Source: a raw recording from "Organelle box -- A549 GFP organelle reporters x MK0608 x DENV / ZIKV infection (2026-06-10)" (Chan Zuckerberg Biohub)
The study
Live human A549 lung adenocarcinoma cells, each well carrying one GFP organelle marker and one mCherry virus reporter, are imaged with or without dengue or Zika virus, and with MK-0608 (an inhibitor of viral genome replication) or its solvent DMSO.

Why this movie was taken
It is one of 9 fields of well 010, uninfected with 30 µM MK-0608, a control for the drug without virus; companion wells are uninfected with DMSO and dengue-infected with DMSO or drug. Top left: GFP-SEC61B (endoplasmic reticulum), maximum projection that may not span the full cell depth. Top right: label-free phase, one plane. Bottom left: mCherry pAL40, a dengue infection sensor; from general knowledge, such sensors are anchored in the endoplasmic reticulum and move to the nucleus when cut by viral protease. Bottom right: merge, GFP green, mCherry magenta. Spinning-disk confocal, 0.352 µm per pixel, gamma 0.7, fixed contrast; the brightest parts can saturate. Only 4 frames, at 0, 6, 12 and 18 h after the first; cells can move, divide or detach unseen between them. Bleaching, drift and focus are uncorrected. Fields of one well may overlap. The field was not chosen for its content and may be uneventful.

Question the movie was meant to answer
In uninfected cells given the drug, do the endoplasmic reticulum marker, the sensor's distribution or the cells themselves change over 18 h, and if so how?

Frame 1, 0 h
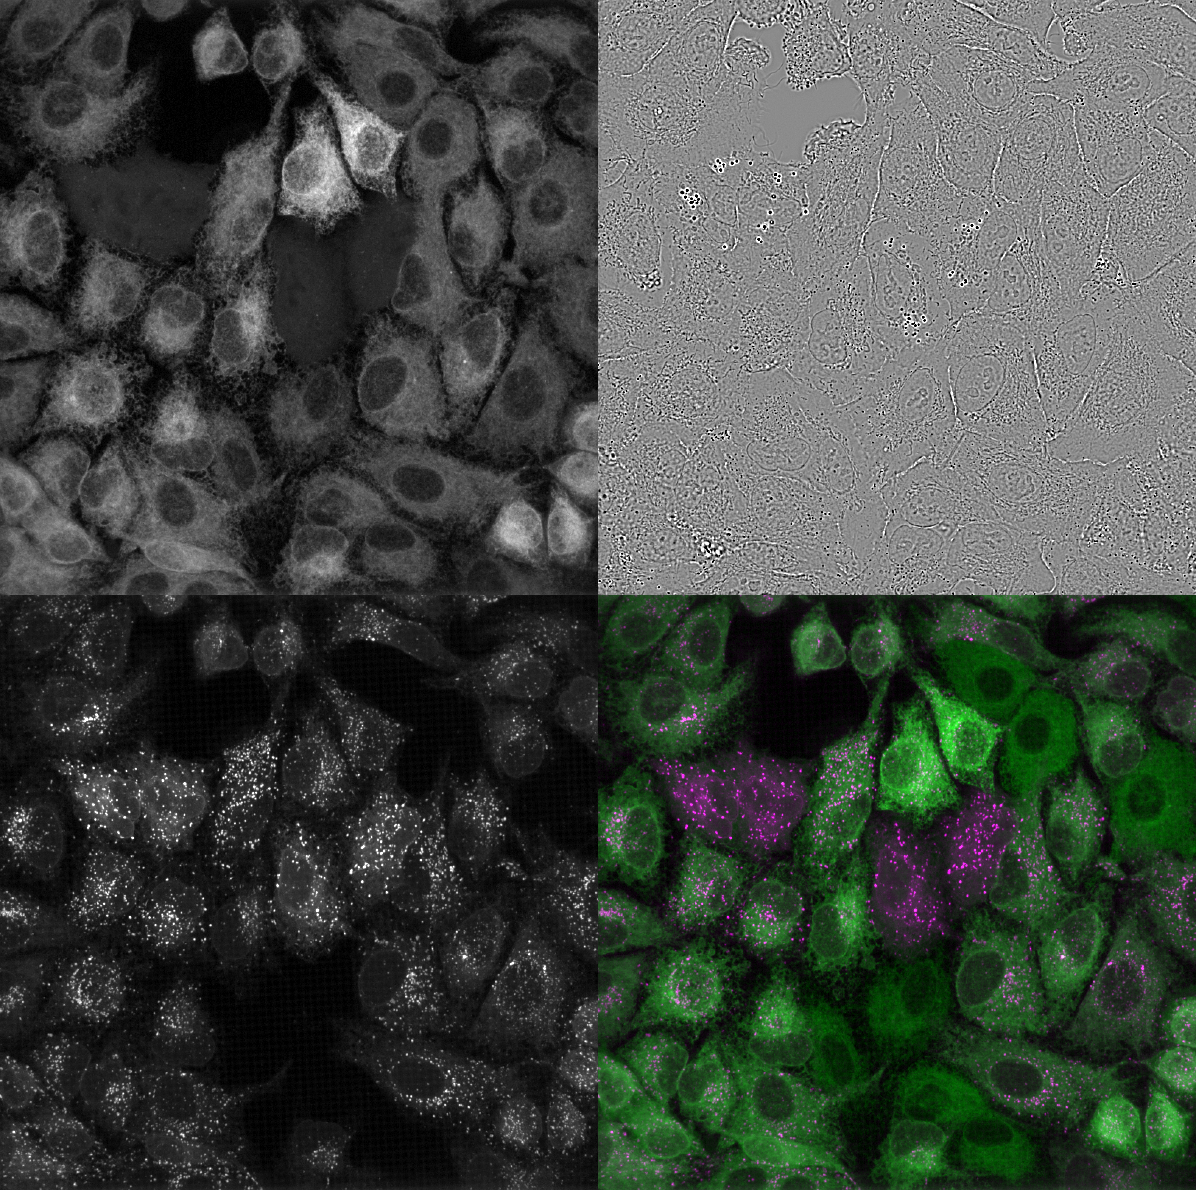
These A549 cells, derived from lung epithelium, carry two engineered proteins. GFP-SEC61B sits in the endoplasmic reticulum (ER) membrane, which is continuous with the nuclear envelope and is where dengue would build its replication sites. The sensor should stay tethered until a viral protease cuts it and releases mCherry to the nucleus. MK-0608, an adenosine analogue, stops viral RNA synthesis; with no virus here, any change must come from the drug, the reporters, imaging or ordinary culture growth.

The cells form a spread, nearly confluent layer with one main gap, about 1,300 µm². Their ER looks intact, with nuclear rims and a lacy periphery; in a few cells a lobed or off-centre nucleus already sits beside a dense ER mass. Expression is mosaic: some cells make GFP with almost no sensor, while a few make sensor with almost no GFP.

The sensor shows no clear nuclear accumulation, as expected without protease. Cytoplasmic puncta are its most conspicuous form but hold only about a third of its signal; the rest is a haze that, in the GFP-poor cells, faintly outlines the nuclei, suggesting sensor in the nuclear envelope and ER. The puncta are probably lysosomes, where mCherry can keep fluorescing (PMC3931630), though aggregates are possible. The GFP-poor cells have especially bright puncta and contain refractile vesicles in phase, perhaps lipid droplets or vacuoles, so these features predate the time course.

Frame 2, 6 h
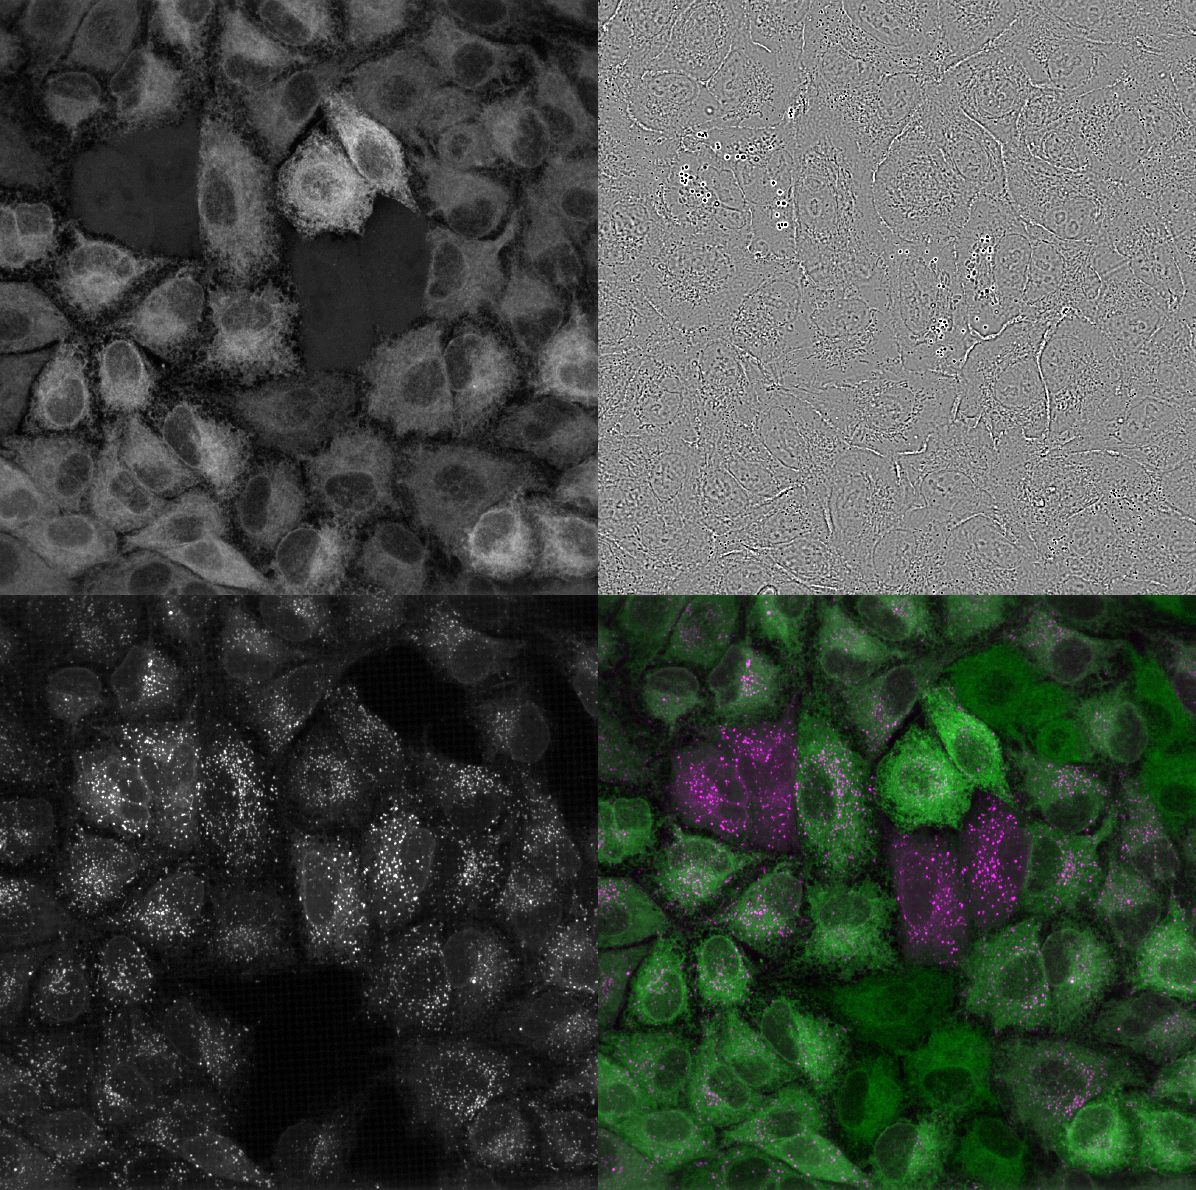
The layer has closed its main gap: cells at the edge appear to have spread and crept into the free space, so cells carrying GFP-SEC61B now lie where bare substrate was. The two compact cells beside it are no longer recognisable as such and have probably flattened. A compact, GFP-bright pair near the lower right has also spread, and its ER looks dimmer, as expected when the same membrane is laid out in a thinner cell. Motility and spreading therefore continue in the drug, with no obvious blebbing or death. At the left edge, two small nuclei are pressed together inside what looks like one ER network. A binucleate cell or a lobed nucleus is as likely as a pair of recent daughters, and no division was caught.

The ER keeps its lacy periphery and nuclear rims, without obvious fragmentation or swelling. The mosaic also holds: the GFP-poor cells remain in place, with their bright sensor puncta and refractile vesicles.

The sensor still shows no nuclear accumulation. In the flat GFP-poor cells, where GFP bleed-through is unlikely, mCherry outlines the nuclei, and the haze over them is no brighter than the haze in the cytoplasm beside them. Membrane-bound sensor over and around the nucleus could explain that; nothing suggests cleavage.

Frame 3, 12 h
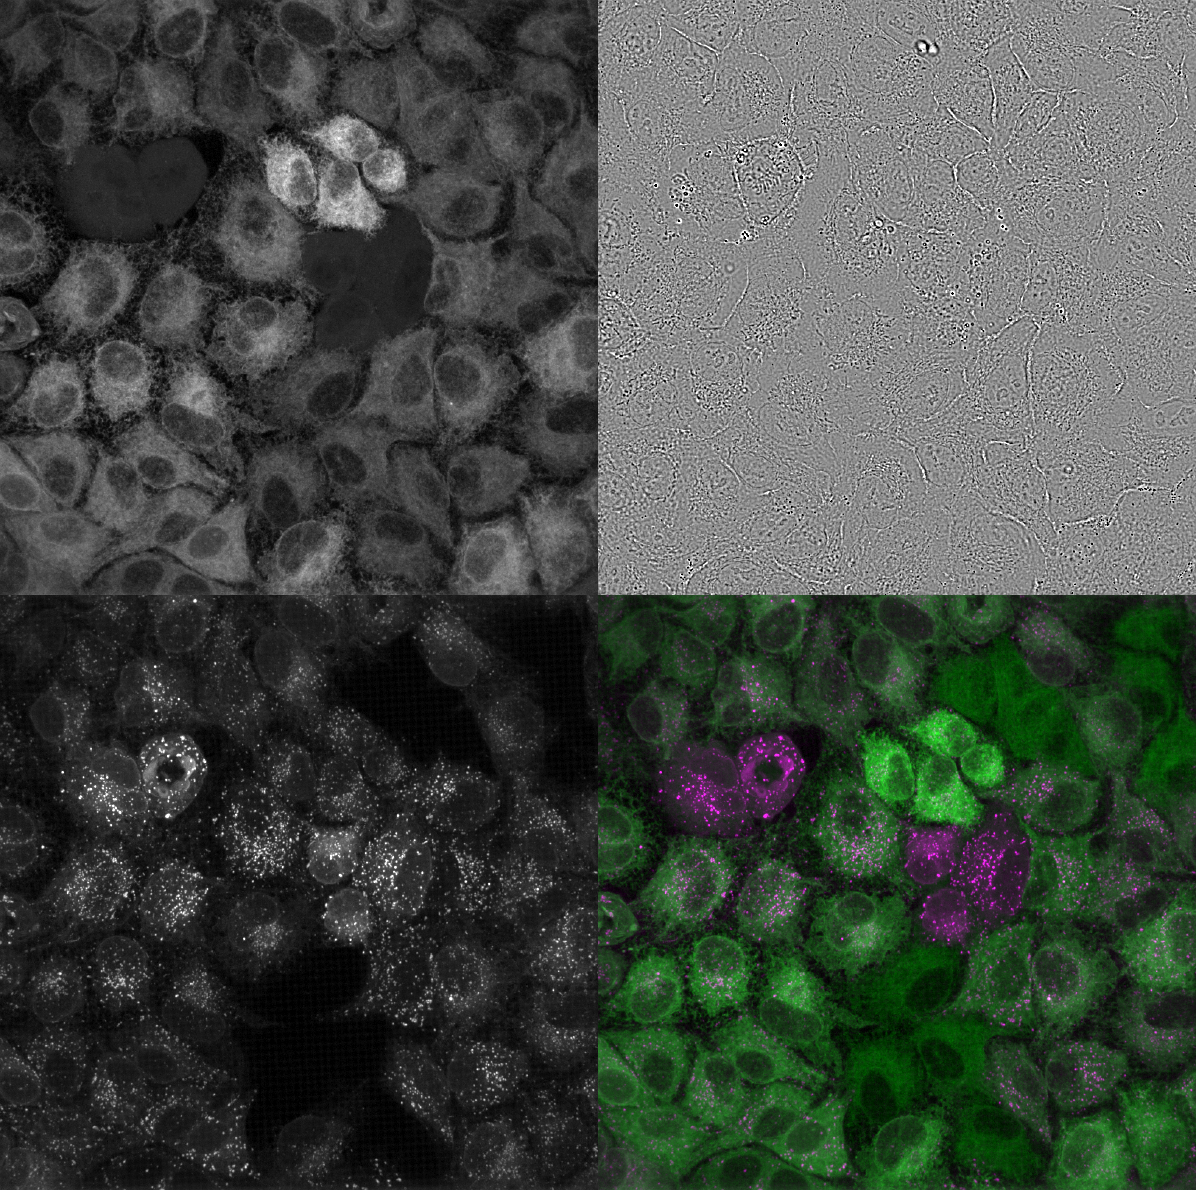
The cells are still dividing in MK-0608. The two brightest GFP-SEC61B cells have become a cluster of four smaller, equally bright ones. One of the central GFP-poor cells has been replaced by two compact cells with the same sensor-rich identity. The divisions fell between frames, but distinctive, inherited expression levels make them the likely explanation. The left-edge pair of nuclei still shares one ER network, which favours a single binucleate cell.

One upper-left GFP-poor cell has rounded and pulled back from its neighbour. It is probably in mitosis, when ER membranes are pushed outward from spindle and chromosomes. Its sensor behaves like ER membrane: a continuous ring surrounds a centre about nine times dimmer. Freely diffusing mCherry should enter that space, and in a rounded cell of a dengue-infected control well it does fill the centre, inside an ER ring. The mitotic cell therefore shows directly that this sensor is still tethered. Rounded cells with displaced ER at the top and left edges may be mitotic too. Thus 30 µM drug does not block entry into division here, though four frames cannot give a rate.

Interphase ER stays lacy with intact rims. Sensor haze overlaps the nuclei of the GFP-poor cells, including the compact daughters, but such haze was there in flat cells before they divided and gives no reason to suspect cleavage. Refractile vesicles look less prominent, but a focus shift could cause this.

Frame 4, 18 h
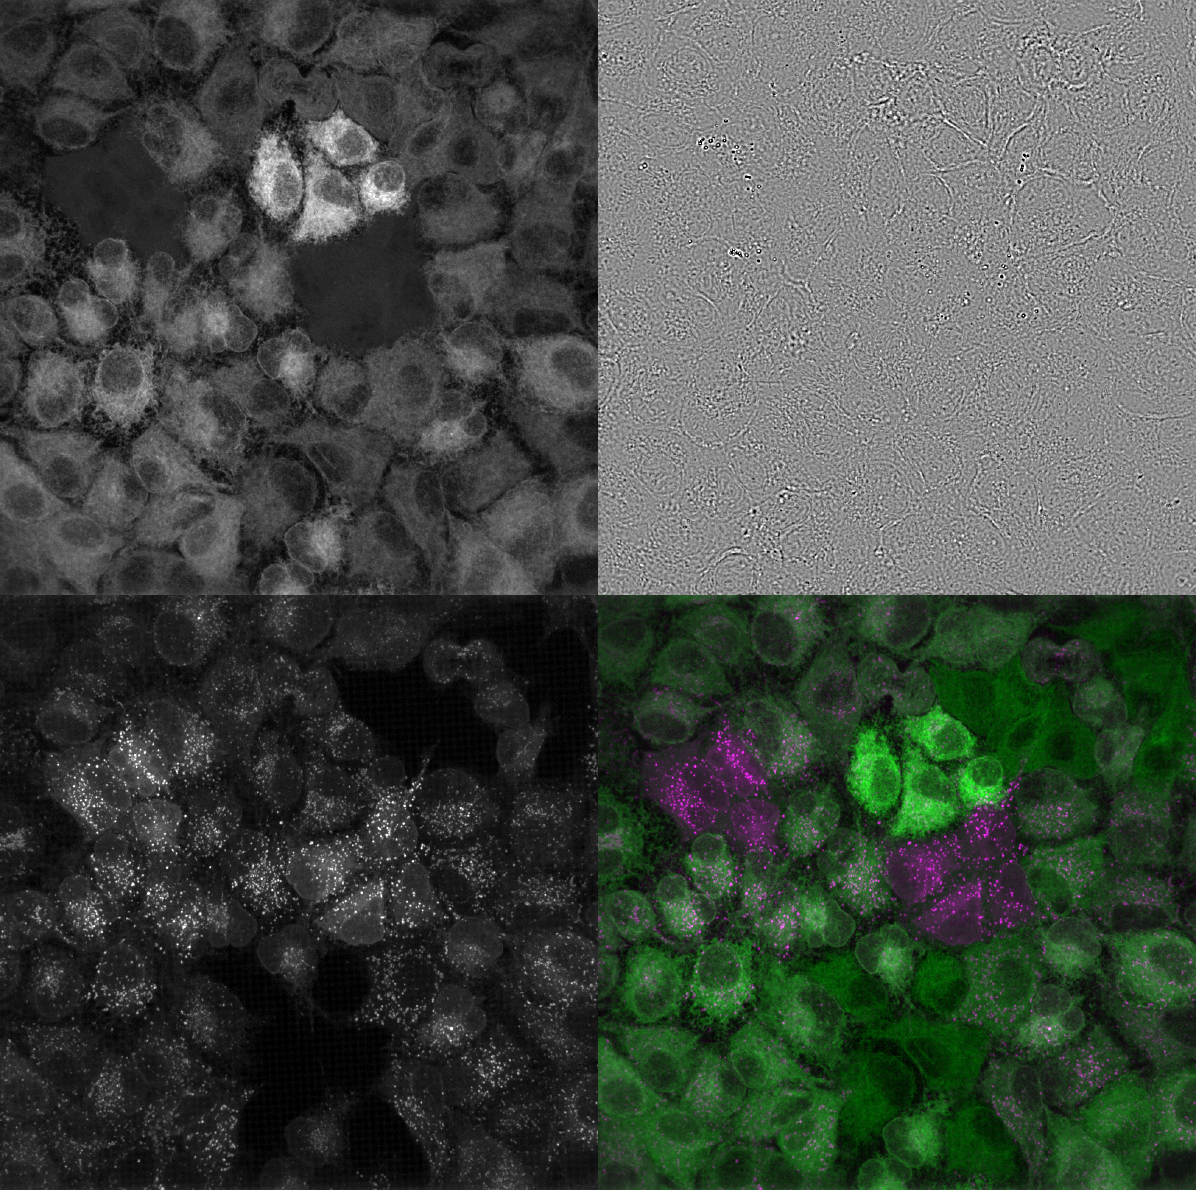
The layer keeps proliferating in MK-0608, and division is now seen nearly directly: a cell at the upper right is furrowed into two lobes, with an ER-poor zone still running through the middle between them, as expected in anaphase or early cytokinesis. A notched pair above the GFP-bright cluster is probably at a similar or slightly later stage. The rounded upper-left GFP-poor cell is gone and its clone now has about three cells, which supports the mitosis reading. The central GFP-poor group has grown from three to four as its large cell probably divided, and the earlier daughters have spread. By eye the field holds roughly 80 cells, against about 55 at the start.

More cells, at mid-left and lower centre especially, now look compact, with off-centre, often lobed nuclei beside a dense ER mass and gathered sensor puncta. A few looked like this from the first frame, and uninfected DMSO wells contain them too, so crowding and recent division explain them without a drug effect. Other interphase ER remains lacy with intact rims.

The sensor remains part puncta, part haze, and no nucleus stands out above its cytoplasm, so there is no sign of cleavage. The brightest puncta have dimmed by about a quarter since the start, as in DMSO fields, so bleaching or turnover is likelier than the drug. A few refractile vesicles remain in the upper-left clone, but phase is softer across the field, so their fewer number cannot be read.

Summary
A549 cells carry GFP-SEC61B in the ER and nuclear envelope, plus a sensor expected to send mCherry to the nucleus only after dengue protease cuts it. MK-0608 targets viral RNA synthesis, and these cells have no virus. At 0 h they formed a nearly confluent layer with lacy ER and nuclear rims; about a third of the sensor signal lay in puncta and the rest in a haze that outlined some nuclei. By 6 h spreading cells had closed the main gap. Between 6 and 12 h the two brightest GFP-SEC61B cells became four and the central GFP-poor pair became three, most likely by division. At 12 h an upper-left GFP-poor cell was rounded, probably in mitosis, with the sensor ringing an empty centre as ER membrane does. By 18 h the central group numbered four, and an upper-right cell was furrowed into two lobes. Daughters kept their parents' expression levels. Most interphase ER stayed lacy, but more cells at 18 h were compact, with dense ER beside an off-centre, often lobed nucleus.

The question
Mostly answered for this field. Across all four frames most interphase ER keeps its network and nuclear rims. No nucleus stands out in mCherry, whereas nuclei fill brightly in a dengue-infected DMSO field, and the mitotic cell shows the sensor still on membrane. A similar published sensor also shows no nuclear rise in uninfected cells (PMC9640912). The cells do change: they close the gap, divide, and rise from roughly 55 to 80 by eye (about 63 to 76 in one DMSO field), with no obvious death. Drug exposure therefore permits motility and division. Compact cells and dimming puncta also occur in uninfected DMSO fields, so neither needs a drug effect. A modest change in growth rate or a subtle ER effect cannot be excluded from a few fields, with bleaching and focus uncorrected.

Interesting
1. Reporter expression is mosaic and apparently inherited: GFP-poor cells and sensor-negative patches persist through 18 h. This suggests stable differences in integration or silencing (fairly sure). Sensor-negative cells could be miscounted as uninfected. Test by sorting and regrowing them, measuring transgene copies, and staining infected wells for viral antigen.

2. About a third of the mCherry signal sits in puncta even without protease, in drug and DMSO alike, perhaps because lysosomes retain mCherry after sensor turnover, although aggregates are possible (moderately sure of a lysosomal origin). Bright puncta over a nucleus could hide a weak nuclear signal; mitotic cells avoid this, since released mCherry should fill their ER-free centre. Test with LAMP1 or LysoTracker, lysosomal inhibitors, and mCherry blots.

3. Refractile vesicles concentrate in GFP-poor, sensor-rich cells at 0 and 6 h, and a few remain in the upper-left clone at 18 h. GFP-poor cells in three other fields, one of them drug-treated, lack comparable clusters, so neither low GFP nor the drug is enough. They could be lipid droplets reflecting a clonal metabolic difference or sensor-induced ER stress (unsure; few clones). Test with BODIPY, ER-stress markers and sensor-free controls.

